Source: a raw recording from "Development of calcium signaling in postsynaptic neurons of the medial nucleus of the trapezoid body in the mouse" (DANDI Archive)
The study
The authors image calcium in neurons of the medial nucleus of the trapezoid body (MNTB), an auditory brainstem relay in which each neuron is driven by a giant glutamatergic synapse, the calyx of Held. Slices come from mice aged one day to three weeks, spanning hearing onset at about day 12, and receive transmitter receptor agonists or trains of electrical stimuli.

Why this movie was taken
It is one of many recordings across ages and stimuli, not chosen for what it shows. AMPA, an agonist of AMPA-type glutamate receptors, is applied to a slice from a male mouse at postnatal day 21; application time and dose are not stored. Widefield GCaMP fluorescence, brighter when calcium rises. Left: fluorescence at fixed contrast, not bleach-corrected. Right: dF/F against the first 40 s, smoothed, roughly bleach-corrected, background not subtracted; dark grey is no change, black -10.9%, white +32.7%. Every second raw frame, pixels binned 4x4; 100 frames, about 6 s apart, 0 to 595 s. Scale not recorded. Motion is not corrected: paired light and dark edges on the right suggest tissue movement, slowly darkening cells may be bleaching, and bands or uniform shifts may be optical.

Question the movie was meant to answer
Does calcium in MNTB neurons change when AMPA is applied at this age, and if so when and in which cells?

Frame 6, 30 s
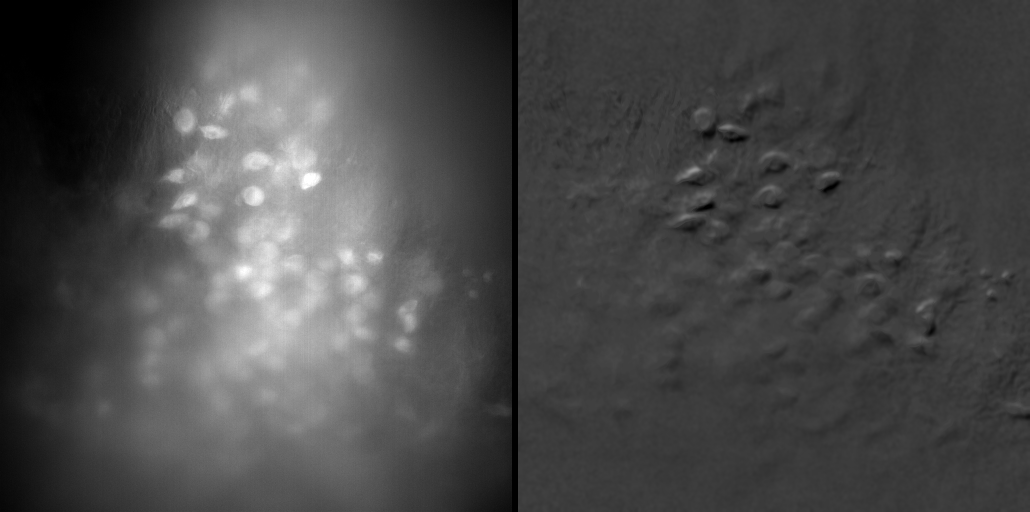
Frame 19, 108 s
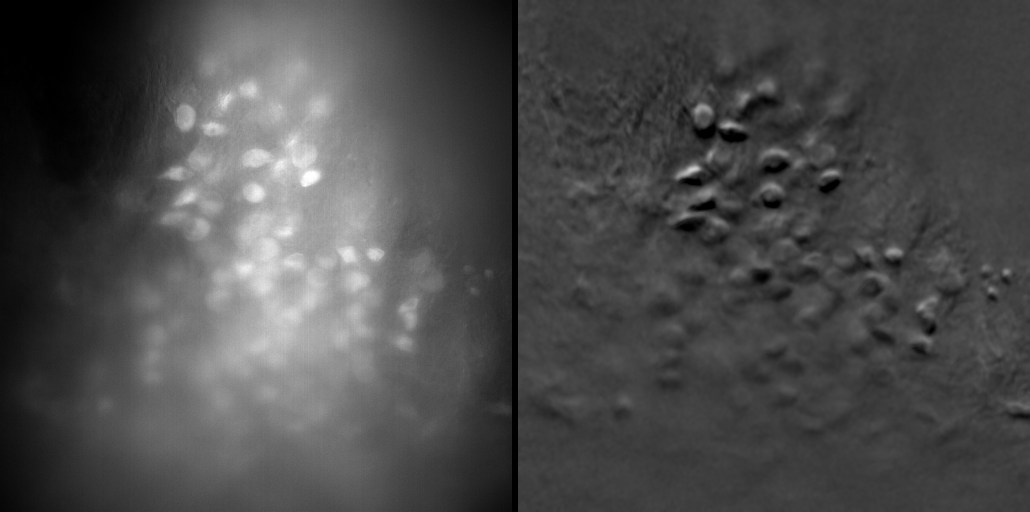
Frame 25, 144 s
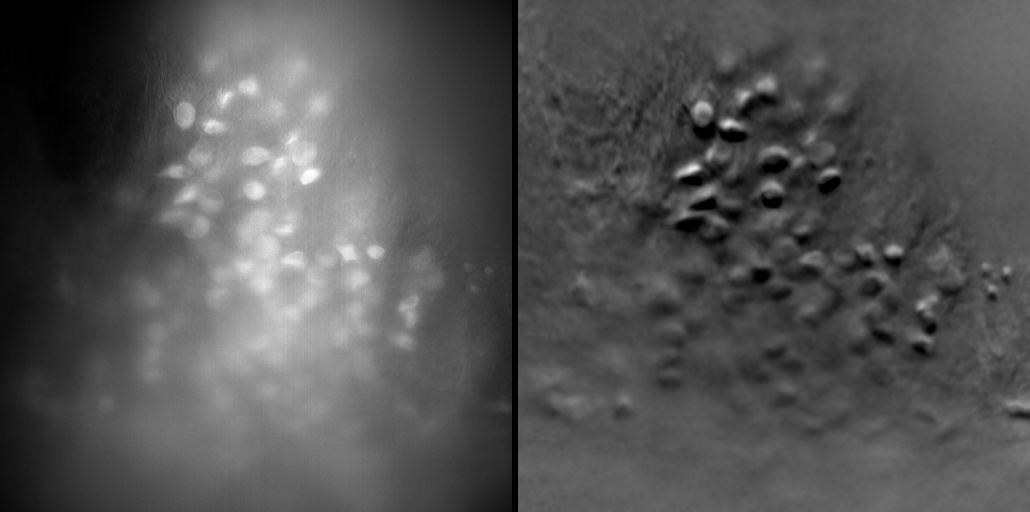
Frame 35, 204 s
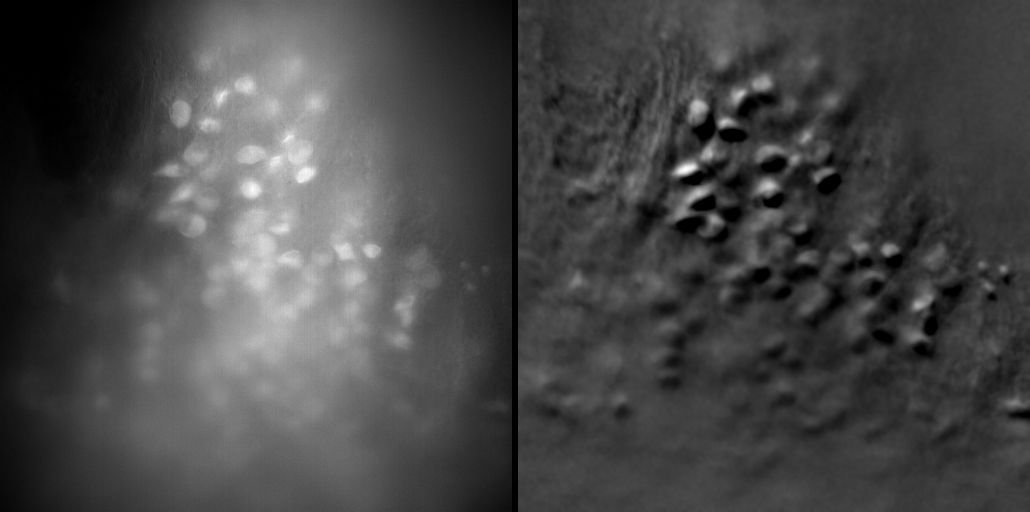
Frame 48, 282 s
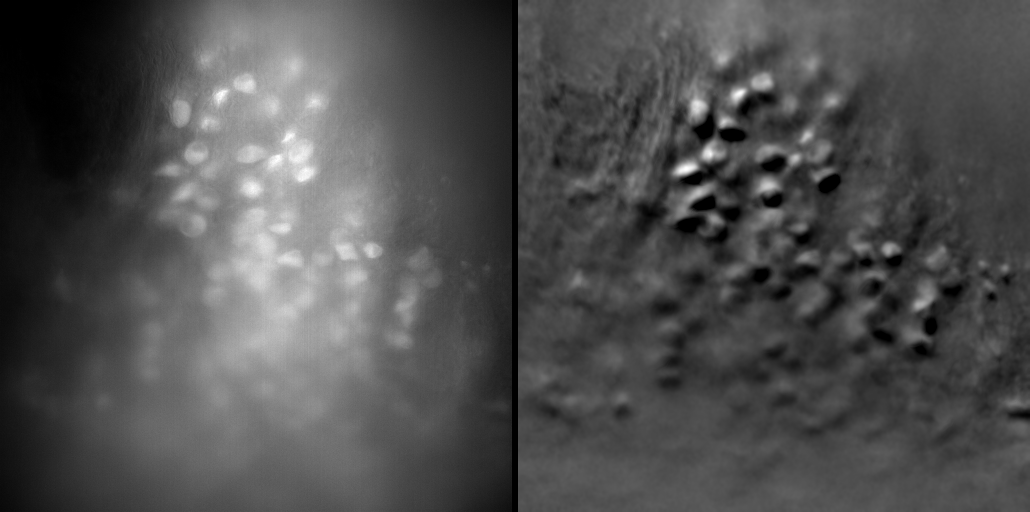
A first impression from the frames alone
Only a minority of P21 MNTB neurons raise calcium together at 144 s, and their recoveries differ widely. By the frame notes, several somata brighten as whole cells from 144 s, by 1 to 5% of the local light, and peak by about 156 to 170 s. The narrow soma is back by about 174 s, while the blurred one stays high. Neighbours show only movement rims. Established: bath AMPA should reach every principal neuron, and AMPA receptors desensitize. Inference: responders may differ in calcium-permeable receptors, buffering, pumping, potassium current, health or drug access. A split into brief and lasting responders within one mature nucleus is not explained by the background.

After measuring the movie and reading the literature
A few mature relay neurons brighten near AMPA arrival
In one brainstem slice from a three-week-old mouse, 3 of 102 examined cell-sized regions brightened clearly within the same six seconds, probably as the drug AMPA arrived, and three others brightened 30 to 95 seconds later, but a split into brief and lasting responders was not shown.

MNTB neurons are often treated as uniform relay cells, so a bath agonist might be expected to light them up together. The first reader saw about seven somata brighten at 144 s in this P21 slice and read their recoveries as a split within the nucleus.

What cannot be tested comes first. There is no vehicle or blocker movie, and application time is not stored, so drug dependence is inferred.

The brightening itself is real, in fewer cells. After drift correction, 3 of 102 regions step up clearly between frames 24 and 25 as filled cell bodies: narrow, middle and top, by 6.1%, 4.7% and 2.5% of local light. Two other steps look like rebounds from a dip one frame earlier. The number of stepping regions is not exceptional, since jerky frames give more; the evidence is the size and shape of these steps and the quiet around them.

The moment is probably drug arrival. All five AMPA recordings show a field-wide rise beginning at frames 25-28, and somata step up together at frames 25-27 in the P14 slice, the P7 slice and one other P21 slice.

The proposed split fails. Half-decay from peak is 24 s in the narrow cell and 36 s in the middle cell, but correcting each for its own earlier drift brings both to about 30 s; the blurred cells that seem to stay bright were already gaining contrast by refocusing. An age explanation of the minority is also not shown: 5% of regions rose over 2% here, but only 7% did at P7.

Three more somata brighten later in frames with little motion, at about 174, 180 and 210 s. The automatic filter finds up-steps after frame 26 in 9 of 102 regions here and 14 of 161 in a second P21 slice, but none in a third. Such steps also occur before the drug, down-steps are common, and a recount gives no significant excess afterwards (p about 0.1 to 0.2). I withdraw the earlier p = 0.02, which rested on selection by eye.

The source paper reports that the mean AMPA response is smaller at P21 (9.1% against 23.0% at P7) and says cells vary little in percent change; in passages read it counts no silent or late cells. The nearest parallel opened is staggered agonist responses in hippocampus. What remains is a modest single-cell description of one slice. Keeping every second frame limits synchrony to about 6 s; out-of-focus light and depth drift could hide many responders.

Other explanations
1. Movement or focus change. For: large drift over the whole movie; top cells were gaining contrast by refocusing before 144 s; two of the frame-25 steps look like rebounds; jerky frames give more steps. Against: filled somata, size of the narrow and middle steps, no correlation with adjacent frames. As cause of the narrow and middle steps 0.07; of weak steps and of apparent persistence in blurred cells 0.6.
2. Spontaneous transients by chance. For: up-events occur before drug arrival, in 3 cells here (two only in jerky frame 18) and 1 in rec_16244233. Against: three quiet cells in one 6 s frame, at the time of the field-wide rise. 0.08 for the 144 s steps; 0.5 for the later rises.
3. Illumination or drug-solution fluorescence. Could explain the 3-5% diffuse rise; cannot by itself explain steps confined to single somata after local normalisation.
4. Cell differences in calcium-permeable receptors, buffering, potassium current, health or drug access (first reader). Untested.

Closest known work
PMC13679670 (opened): same data, nucleus, drug and age; reports the smaller mean P21 response. Left over as new: only the single-cell description, that 3 of 102 regions step at 144 s and others later.
PMC12839610 (opened, passages): hippocampal cultures and adult slices; some neurons respond early to domoic acid and KCl and others tens of seconds later, attributed to early GABA release. Same: non-simultaneous responses to bath agonists. Differs: different cell types, drug and proposed cause.
PMC9313431 and PMC6769071 (abstracts only): delayed calcium deregulation under glutamate in cortical neurons; no damage was measured here.
PMC3490774 (abstract only): widefield glutamate calcium imaging in adult spinal slices, most cells responding.

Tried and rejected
Withdrawn from my first version: "4 clear" responders (now 3), late rises "one at a time" (some coincide), and the p = 0.02 rate test of a check (2 before, 21 after), which left out frame-18 events by eye. Recounting all strict a check events in the two P21 movies gives 4 cells before frame 24 and 22 at frames 29-80, p about 0.1, or 23 at frames 27-99, p about 0.2 (normal approximation by hand): no significant excess. (153,69) and (140,138) pass only the looser test of a check. Strict down-steps after frame 26 are also common: 7 cells here beside 9 up, and 5 beside 14 up in rec_16244233, though some are ends of rises. P7 step frames were misnumbered and are now 25-26.
Upper-left dark area as illumination reference: at the display floor, uninformative. Electrical movie: too dark.
Excerpting: one frame in two was kept, so "together" means within about 6 s and faster order is lost; 4x4 binning and 8-bit display coarsen values, and clipping at white is 0.01% of pixels. None of these would create steps confined to single somata. Widefield out-of-focus light and uncorrected z drift can hide responders and distort recoveries.
Searches found no direct match.

